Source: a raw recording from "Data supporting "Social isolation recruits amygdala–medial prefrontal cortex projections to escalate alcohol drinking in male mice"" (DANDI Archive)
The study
The authors image neurons of the basolateral amygdala (BLA) or medial prefrontal cortex in male mice, before or during social isolation, in a cued two-bottle drinking task or a resident-intruder task. They ask how isolation and the amygdala-prefrontal pathway affect drinking and neural responses to alcohol and social contact.

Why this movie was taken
It is one of many recordings, not chosen for what it shows, and may be uneventful. It is one trial (25 of 30) of a session before isolation, offering 15% alcohol and water. Freely moving male mouse Cohort16-M2-4; BLA, one-photon miniscope through a GRIN lens; GCaMP7f brightens when a neuron is active. Left: background-filtered fluorescence. Right: rise above each pixel's 25th percentile in this clip (a difference, not dF/F; dark means below baseline). Clip 0 to 59.7 s, 200 frames about 0.3 s apart, each averaging 3 raw frames. Cue light at 9.8 s signals about a minute of access to both bottles; 20 alcohol licks from 39.8 to 42.6 s; no water licks recorded. The animal is not visible. Scale not recorded; contrast fixed within this movie; no motion or bleaching correction by the preparers, so tissue shifts may mimic signal; view may be rotated or mirrored.

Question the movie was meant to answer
Does BLA fluorescence change around the cue or the alcohol licks, and if so, when and in which parts of the field?

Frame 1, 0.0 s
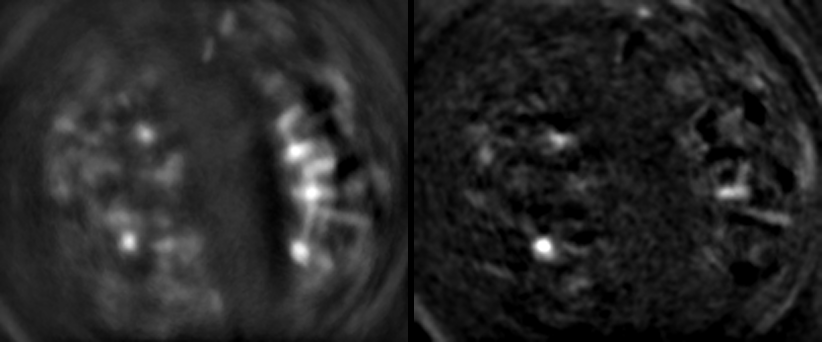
The basolateral amygdala is mostly glutamatergic projection neurons, with a minority of GABAergic interneurons that keep their firing sparse. Known from other work, these neurons learn the value of cues and outcomes and send that information to prefrontal cortex, striatum and central amygdala. Spikes let calcium into the cell and GCaMP7f brightens within a fraction of a second; in fly visual neurons it halves in about 0.3 s after a brief stimulus [PMC10060165], though strong bursts probably fade more slowly, so even brief firing should last several frames here. The trial asks whether this population responds to a light announcing alcohol and water, or to licking alcohol, in a mouse not yet isolated.

About ten seconds before the cue, the population is in a sparse, ongoing state. One compact, soma-sized source in the group on the left stands well above its own baseline, probably a neuron with elevated calcium, while most of its neighbours sit near baseline. A second, higher in that group, is more weakly raised beside a dark flank, so displacement may add to it. In the densely bright group across the dim central zone, the brightest source is also clearly raised, by roughly half as much as the strongest left-group cell, and may be another active neuron. Most of that group's remaining brightness is standing fluorescence, and its thin, straight processes, perhaps vessel edges or neurites, carry paired bright and dark flanks, which suggests the tissue is displaced rather than these structures being active.

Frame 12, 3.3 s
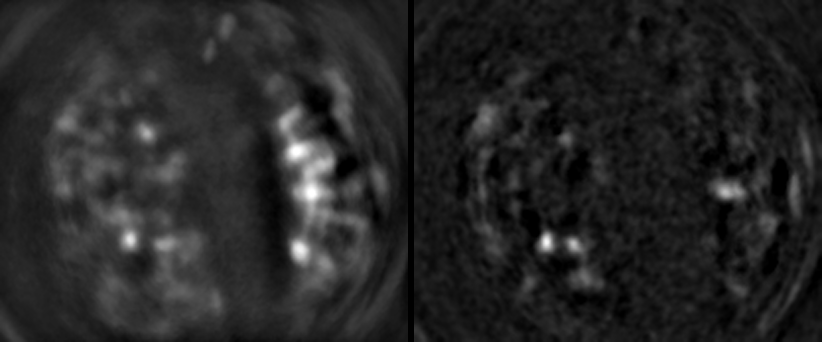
A second neuron beside the strongly active one in the left group becomes active on its own while the mouse waits, with the cue still more than six seconds away. It sits near baseline until 2.1 s, rises by 2.7 s and holds at 3.3 s, a compact local rise that fits a burst of spikes. Its neighbour dims only gradually, losing about half its rise by 3.3 s; that is slower than GCaMP7f clears after brief firing, so the cell probably kept spiking at a falling rate, although slow clearance after a strong burst could contribute. A neuron at the group's outer margin brightens at 0.3 s and fades over the next two seconds, and the weaker source higher in this group also dims.

By 3.3 s the tissue has probably shifted: paired flanks along the process across the dim zone have faded, while new dark and bright edges appear, mainly in the left group. The raised source in the far group stays raised throughout, despite the shift, so it is probably an active neuron. This is sparse, asynchronous baseline activity, not a cue response.

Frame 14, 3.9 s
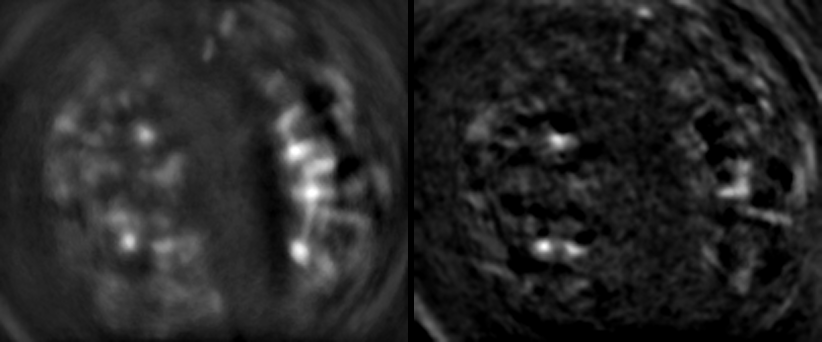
The left group is now dominated by movement, with little new neuronal firing. Its sources gain a dark flank on one side and a bright one on the opposite side, all in the same direction, and the flanks grow through 3.9 s. The arcs along the lens rim change too, so the image is probably shifting, as when a mouse moves its head and the miniscope flexes. The far group moves much less, so the field does not shift as one rigid sheet. The source higher in the left group seems to switch on, but most of its brightening follows the shift while the dark flank beside it deepens, so I read this mainly as displacement.

The two neighbouring neurons in the left group stay raised, the second dimming more than the first, which fits calcium outlasting or slowly following their earlier firing. The far-group source stays raised as well, but its rise has changed from a compact spot to an L-shaped edge, so how much of it is calcium is less certain.

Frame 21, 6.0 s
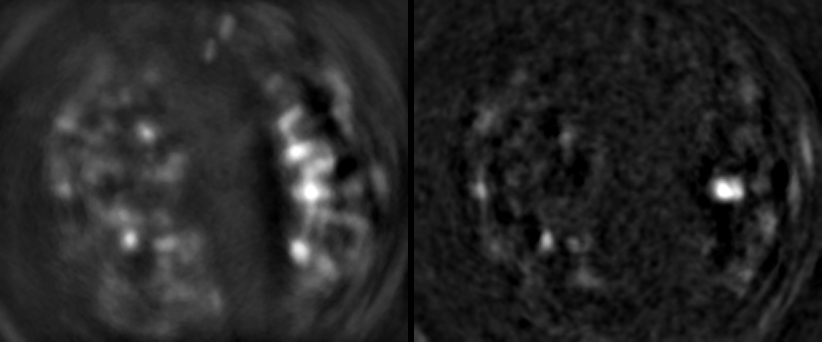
A neuron in the far group fires strongly while the mouse still waits, almost four seconds before the cue. Already moderately raised, it begins to brighten at 4.2 s, becomes a compact, intense rise by 4.5 s, and stays at the top of the display range through 6.0 s. The displacement flanks nearly vanish at 4.5 s, return by 5.1 s and change again by 6.0 s, yet this rise holds its place, so calcium is the better explanation and this is an active source. Its persistence suggests repeated spiking, though its two-lobed shape could mean two adjoining neurons. A second far-group source, near the group's lower end, brightens over the same second, peaks around 4.8 s and then fades, as after a shorter burst.

In the left group, the two neighbouring neurons fade, the second to about half its 3.3 s peak by 6.0 s, probably as firing slows and calcium is cleared. The source above them dims as the shift relaxes, supporting displacement. A small source at the group's outer margin rises from about 5 s, probably another neuron. Activity is passing between individual cells, without a population-wide response.

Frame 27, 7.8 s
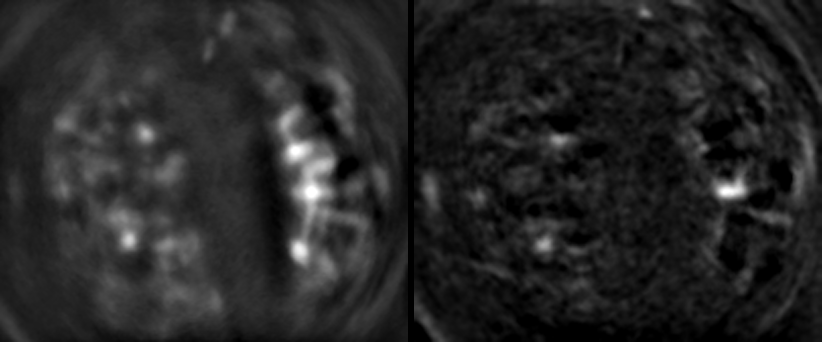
The far-group neuron sustains its activity as the cue nears, now more than three seconds after its rise. Its fluorescence stays high and in place from 6.0 to 7.5 s, and only its outline narrows by 7.8 s. GCaMP7f would probably have faded noticeably after a single brief burst, so the cell, or adjoining pair, is probably still spiking. The first neuron in the left group also stays moderately raised instead of fading further, while the source at that group's outer margin falls towards baseline, as expected of a briefer bout of firing.

From 7.5 s the tissue probably shifts again, in nearly the same direction as at 3.9 s and again mostly in the left group; the thin processes below the active far-group neuron sharpen as well. The higher left-group source brightens against a dark flank, so I cannot call it firing. Two seconds before the cue, activity remains confined to a few cells.

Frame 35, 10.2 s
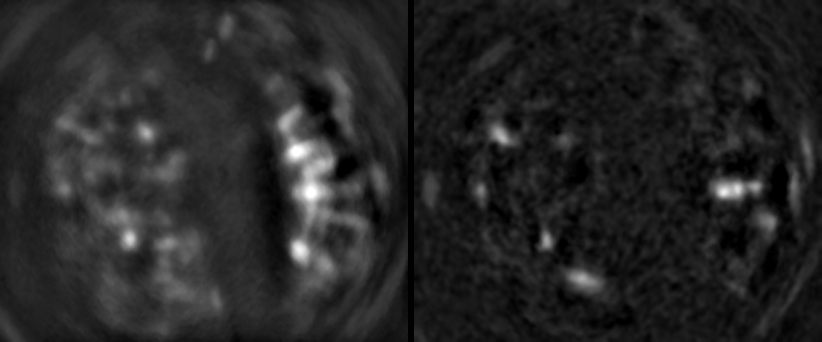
Two more neurons in the left group become active in the last second or so before the cue, so their firing cannot be a response to the light. One at the group's lower edge begins rising by 8.7 s and is a distinct soma-sized source by 9.0 s. The other, near the upper outer edge, emerges from a faint arc over the same frames, peaks around 9.3 s and dims slightly by 10.2 s. Both persist as the displacement flanks collapse at 9.0 s, which favours calcium, whereas the higher left-group source fades with them, again pointing to displacement.

The far-group activity continues and gains an outward extension from about 8.4 s, probably an adjoining neuron or neurite joining in. A small far-group spot below it is distinct by 9.3 s, half a second before the light, so it is not cue-evoked either. The light comes on at 9.8 s, and these sources barely change by 10.2 s. One site at the far group's outer edge, quiet and well below its own baseline for the first ten seconds, just begins to brighten at 10.2 s. Only 0.4 s has passed; whether that continues remains to be seen.

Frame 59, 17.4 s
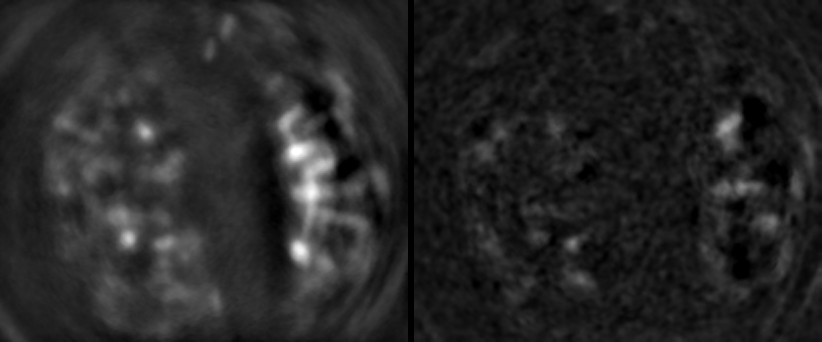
A neuron at the far group's outer edge becomes active just after the cue, while cells active before it wind down. Its site lies well below its own baseline through 9.9 s, then rises from 10.2 s and levels off by about 10.8 to 11.1 s. The rise is compact and in place, with no matching dark flank, so calcium is the best explanation. Starting within half a second of the light, it is the best candidate so far for a cue response, but other neurons made similar rises before the light, so one trial cannot exclude coincidence.

The second neuron of the left pair fires again between 11.7 and 12.6 s and stays raised, about as strongly as in its burst near 3 s; that earlier bout weakens any link to the cue. The far-group pair fades to a weak remnant by 17.4 s, and the lower-edge and upper outer left neurons and the far-group spot also dim. The cue could have suppressed them, but bouts ending by themselves would look similar.

A fainter lower-margin source appears from 15.0 s. At 16.2 to 17.1 s an upper far-group source rises sharply and holds, with little tissue shift, so it is probably a neuron. A left outer-margin neuron fires briefly near 16.8 s.

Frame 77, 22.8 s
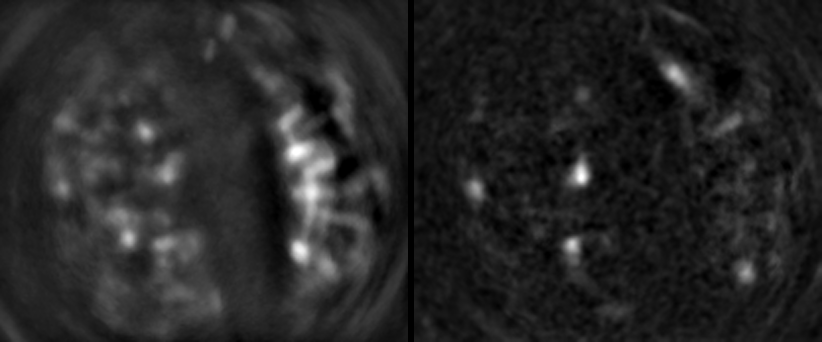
Several neurons become active within about two seconds, around 12 to 13 seconds after the cue. A neuron at the left group's inner edge, facing the dim zone, goes from near baseline at 21.9 s to one of the strongest sources by 22.8 s and brightens in the fluorescence too, as expected of a burst of spikes. An elongated source at the far group's upper end switches on in the same few frames, holding its place with little tissue displacement, so it is probably a neuron as well. A left outer-margin neuron starts earlier, near 21.0 s, and a compact far-group source near the lower end from 21.9 s. The second neuron of the left pair strengthens for a third time from 20.1 s and stays high, suggesting renewed firing.

The upper far-group source that rose near 17 s fades smoothly in place over about four seconds, which fits calcium falling as its firing ends. The near-coincidence could reflect shared input as the mouse moves, or chance; it is late for a simple cue response and 17 seconds before licking.

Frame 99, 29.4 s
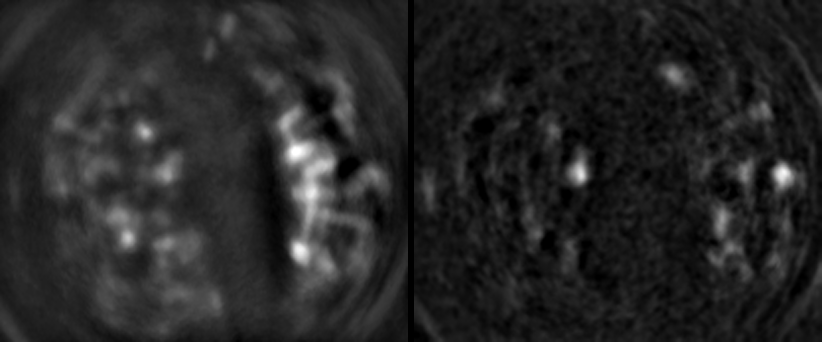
Activity passes from the neurons that fired together to a cell at the far group's outer edge, about ten seconds before licking. It is the same site that brightened just after the cue. It climbs from 24.9 to 25.5 s, rises again from 27.6 to 28.2 s and is the strongest in the field by 29.4 s. It holds its place as surrounding flanks change, so calcium from repeated spiking is the best explanation.

The left group's inner-edge neuron peaks near 23.7 s, then declines but remains clearly raised, so its firing probably tapers. The outer-margin neuron and the second neuron of the left pair fade sooner. The elongated far-group source stays in place and fades smoothly through 29.4 s, as expected of an active neuron winding down.

From 27.3 s, dark flanks open in both groups, suggesting another tissue shift, though a small one in the far group. A lower inner far-group source raised since about 26 s holds through it and is probably a neuron; the fainter rises beside it remain ambiguous. Nothing here indicates a population-wide response while the bottles are available.

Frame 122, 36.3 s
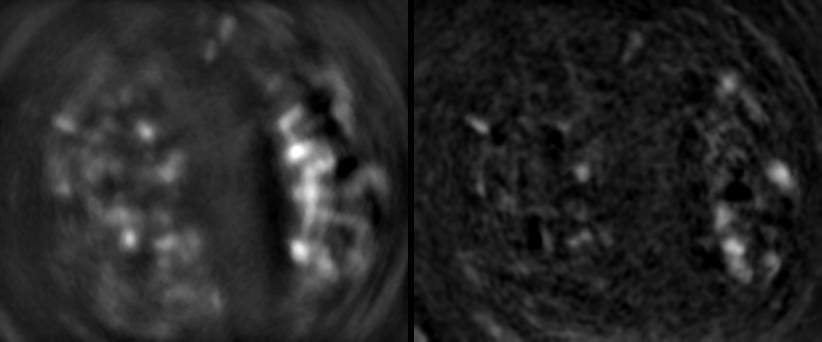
Small sets of neurons keep taking turns as the mouse nears its first alcohol lick, still 3.5 s away at 36.3 s. Along the left group's lower part, three sources in a row become active one after another: the innermost by 30.6 s, the second neuron of the left pair from about 31.5 s, and the first neuron of that pair from 32.7 s. The last peaks around 33.3 to 33.6 s and all three are weaker by 35.1 s. Onsets about a second apart suggest separate bouts or loosely shared input rather than one common pulse. The upper far-group source that fired near 17 s fires again, peaking around 32.4 s. A neuron at the left outer margin rises near 32.5 s and fades within about three seconds, and one above it emerges by 35.1 s, brightening in the fluorescence too.

The far-group outer-edge neuron stays strong until about 35.7 s and is dimming at 36.3 s, while the left inner-edge neuron winds down. A compact far-group patch falls below baseline from 33.0 s and stays low; it lies at the site of the pair that fired before the cue, so that pair has probably gone quiet.

By 36.0 s lower far-group sources brighten. The tissue shifts at the same time, but far too little there to explain the rise, so these are probably neurons. I would not call this anticipation of licking.

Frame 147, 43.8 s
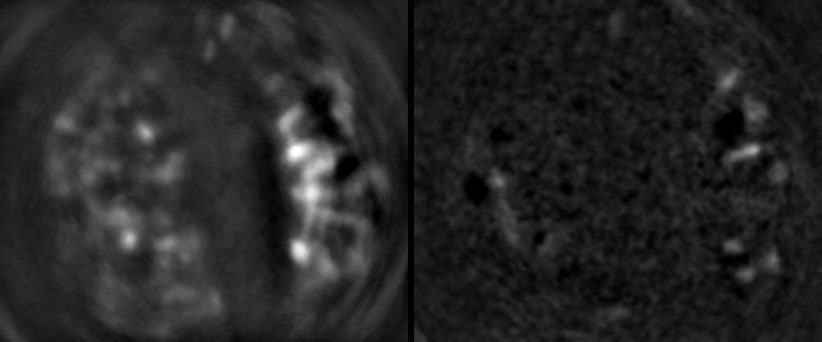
The population shows no broad activation as the mouse licks alcohol, but a few neurons change around the bout. The clearest is a left-group neuron just inside the outer margin. Near baseline at 39.3 s, it lifts slightly as licking begins at 39.8 s, climbs between 40.8 and 42.3 s, and falls after the last lick at 42.6 s. It stays compact and in place, so calcium is the best explanation; the dark patch outside it is a separate site gone quiet. Three far-group sources, one at the patch that was below baseline, rise modestly between 40.2 and 40.8 s, as the tissue also shifts slightly. Similar small sets rose together earlier, so licking need not have driven them.

Other cells wind down, but none starts its decline with licking. The far-group outer-edge neuron was already falling at 36.3 s, has lost about half its earlier rise by the first lick and is weak by 43.8 s; the left inner-edge neuron was fading too. A left outer-margin neuron peaks near 37.4 s and fades through the licks, as does the first neuron of the left pair. The pair's second neuron fires briefly at 39.3 s, just before licking.

From 43.2 s, soon after the last lick, a bar-shaped far-group source rises in place. A patch above it falls below baseline where a source had fired near 32 s, probably as that cell goes quiet.

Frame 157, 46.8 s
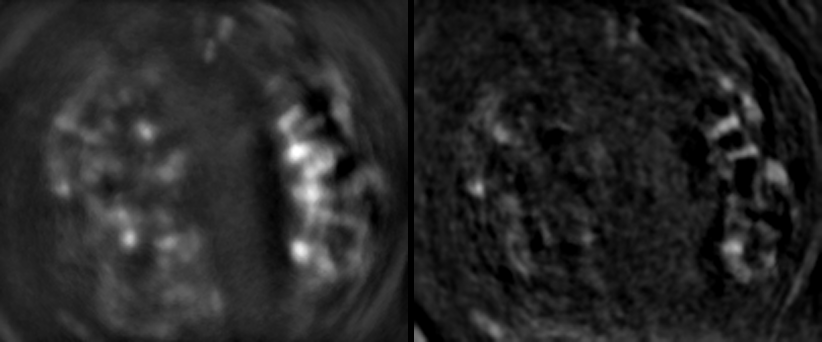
Several neurons become active one and a half to four seconds after the last alcohol lick, while the tissue also shifts. The bar-shaped far-group source stays high in place. A second bar, just above it, appears where the patch was below baseline: it rises sharply from 45.6 s and is strong by 46.5 s. That site fired in the same shape near 17 and 32 s, and its rise far exceeds what the small far-group displacement would produce, so it is probably the same neuron active again. Dark gaps around the bars, a dark flank along the group's inner edge and new rim arcs suggest that movement or defocus, perhaps as the mouse leaves the spout, contributes to the surrounding contrast.

Two lower far-group sources behave differently. One brightens by 44.4 s and is weakening by 46.2 s, which fits a short burst. The other, just above it, climbs from 44.4 to 45.6 s and stays raised. At the left group's outer margin, a site below baseline at 43.8 s rises from 44.7 s to a compact source by 46.8 s, probably renewed firing. These onsets follow licking but do not share one time, and they involve only a few cells, so they are not a population response to alcohol.

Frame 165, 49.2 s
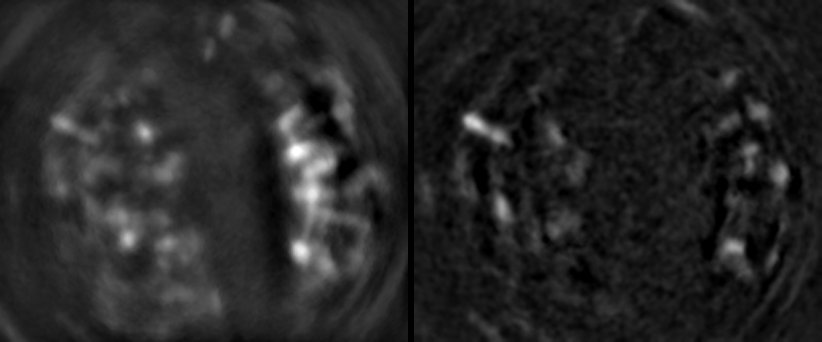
A neuron in the left group's upper outer part becomes active about four to five seconds after the last lick. It is the cell that fired in the last second before the cue. It is beginning to rise at 46.8 s, is strong by 47.7 s and holds its place through 48.3 s, so calcium from a burst of spikes is the best explanation. By 48.9 s a second source lights up just outside it, and by 49.2 s this one is the stronger, the pair forming a short bar along a process already visible in the fluorescence. They are probably two adjoining neurons, because the inner one brightened alone before the cue and the outer one alone near 35 s. A dark flank opening below them means movement may add a little. A lower source rising at 49.2 s keeps most of its rise when the shift is allowed for, so it is probably a neuron too.

The outer-margin neuron fades by 48.9 s, as after a brief bout, and the far-group outer-edge neuron brightens again, peaking near 48 s. The upper far-group bars fade gradually in place, as active neurons would. The sustained source at that group's lower end is still raised. Activity remains confined to a few cells, too late to tie to licking.

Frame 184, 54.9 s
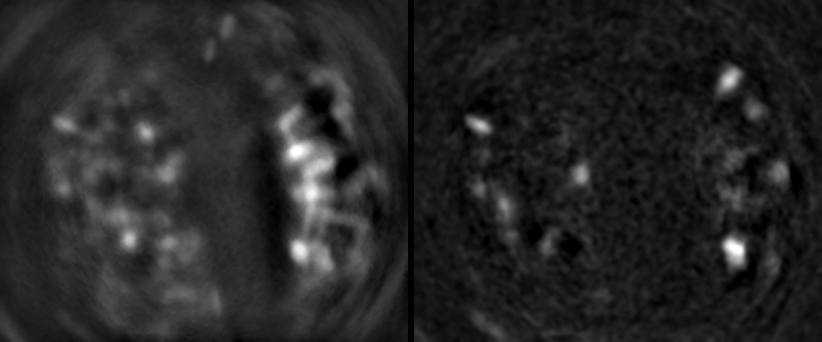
Individual neurons keep taking turns, now in a steadier image: the far group's dark flanks largely relax by 51.0 s, making calcium easier to read. At that group's upper end, a compact neuron strengthens from 50.1 s, is strong by 52.2 s and stays high through 54.9 s, probably through repeated spiking. The sustained lower-end neuron, already moderately raised, brightens sharply between 53.1 and 54.0 s and is the strongest source by 54.9 s, which fits a fresh burst on top of earlier firing. A broader source between them, at the site of the pair active before the cue, rises by 51.3 s and then weakens to a faint patch by 54.9 s.

In the left group, the outermost upper source peaks near 50.4 s and then tapers. It outlasts the flanks, as does the lower source, so both are probably active neurons. Between 53.4 and 54.3 s the inner-edge neuron that burst near 23 s, a weak outer-margin source and the first neuron of the left pair all rise, close in time to the lower-end far-group burst. Shared input is possible, but clusters of this size also occur elsewhere in the trial. At 11 to 12 seconds after the last lick, it does not suggest a response to alcohol.

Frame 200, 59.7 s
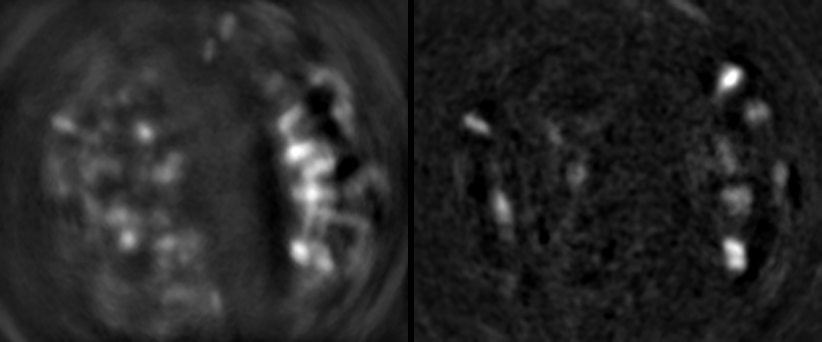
The trial ends with the far group's neurons carrying most of the activity, 12 to 17 seconds after the last lick. The upper-end neuron strengthens by 55.8 s and stays high to 59.7 s, so it has probably fired repeatedly since about 50 s. Its outer neighbour rises to a peak around 56.7 to 57.3 s, then partly fades, and a source above the lower-end neuron follows a similar course, distinct by 56.1 s and dimmer by 58.2 s. The lower-end neuron dips slightly, then recovers by 58.8 s with a second lobe, perhaps an adjoining cell or renewed spiking.

The left inner-edge neuron fades, as after a short bout. A lower-outer left source strengthens at 57.6 s and keeps its rise when the shift is allowed for, so it is probably firing again; the far-group outer-edge source thins beside a dark flank, where movement may contribute.

Across this trial, individual neurons fired in staggered bouts, with no clear population-wide change at the cue or licks. One far-group outer-edge neuron rose just after the light and one left-group neuron rose during the licks, but one trial cannot show that either was a response.

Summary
BLA neurons send learned value to prefrontal cortex, striatum and central amygdala, and local inhibition keeps their firing sparse. GCaMP7f reports that firing as calcium. Throughout this trial a few soma-sized sources took turns above a mostly quiet field, and many fired more than once. One left-group neuron was already active at 0 s. A far-group neuron, or adjoining pair, raised from the start, brightened strongly at 4.5 s, stayed high past the cue at 9.8 s, and faded by 17.4 s. A far-group outer-edge neuron rose from 10.2 s, just after the cue, became strong from about 25 s, was declining by 36 s and was weak by 43.8 s. Several neurons became active within two seconds near 22 s. A left-group neuron rose during the licks (39.8 to 42.6 s), and several more cells followed from 43 to 49 s. Far-group neurons were strong from 52 s to the end. Isolated bouts mostly took two to four seconds to halve; longer ones probably reflect repeated spiking. Tissue displacement mainly affected the left group, as at 3.9 and 7.8 s, and was much smaller in the far group.

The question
The movie answers partly. Mean fluorescence shows no population-wide change at the cue or licks. Most sources seen at 10.2 s were active before the light. The best cue candidate is the far-group outer-edge neuron, which rose between 10.2 and 11.1 s. A left-group rise at 11.7 to 12.6 s came from a cell that had also fired near 3 s. The best lick candidate is a left-group neuron just inside the outer margin: it lifted at about 39.6 s, peaked at 42.3 s and fell afterwards. Three far-group sources also rose modestly at 40.2 to 40.8 s. The outer-edge and inner-edge neurons were fading well before the first lick, so licking did not start their decline. Comparable onsets occur throughout the clip, so any of these could be coincidence. After licking, two far-group bars (43.2 and 45.6 s) and left-group cells (44.7 to 49 s) are probably firing, with some movement, but cannot be assigned to alcohol. One trial, recorded without motion correction, cannot settle single-cell responses.

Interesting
1. Some neurons stay active for ten seconds or more, including the far-group outer-edge cell. This could reflect sustained input or a lasting behavioural state. I am fairly sure of the persistence, less of its cause, because strong bursts may clear slowly. Spike inference aligned to video of the mouse would test it.

2. The same cells fire repeatedly: the second neuron of the left pair near 3, 12, 20, 32 and 39 s, an upper far-group source near 17, 32 and 46 s, and a left upper outer neuron near 9 and 47 s. These may be cells tuned to a recurring behaviour or location. I am fairly confident of the reuse, since the peaks coincide, but not of its meaning. Cell extraction and position tracking across all 30 trials would test it.

3. Small sets become active close together, near 22, 40 and 54 s. Shared input is possible, but clusters this large are about what independently timed bouts would give; my confidence is low. Comparing correlations with time-shuffled traces over the whole session, then silencing prefrontal inputs, would test this.

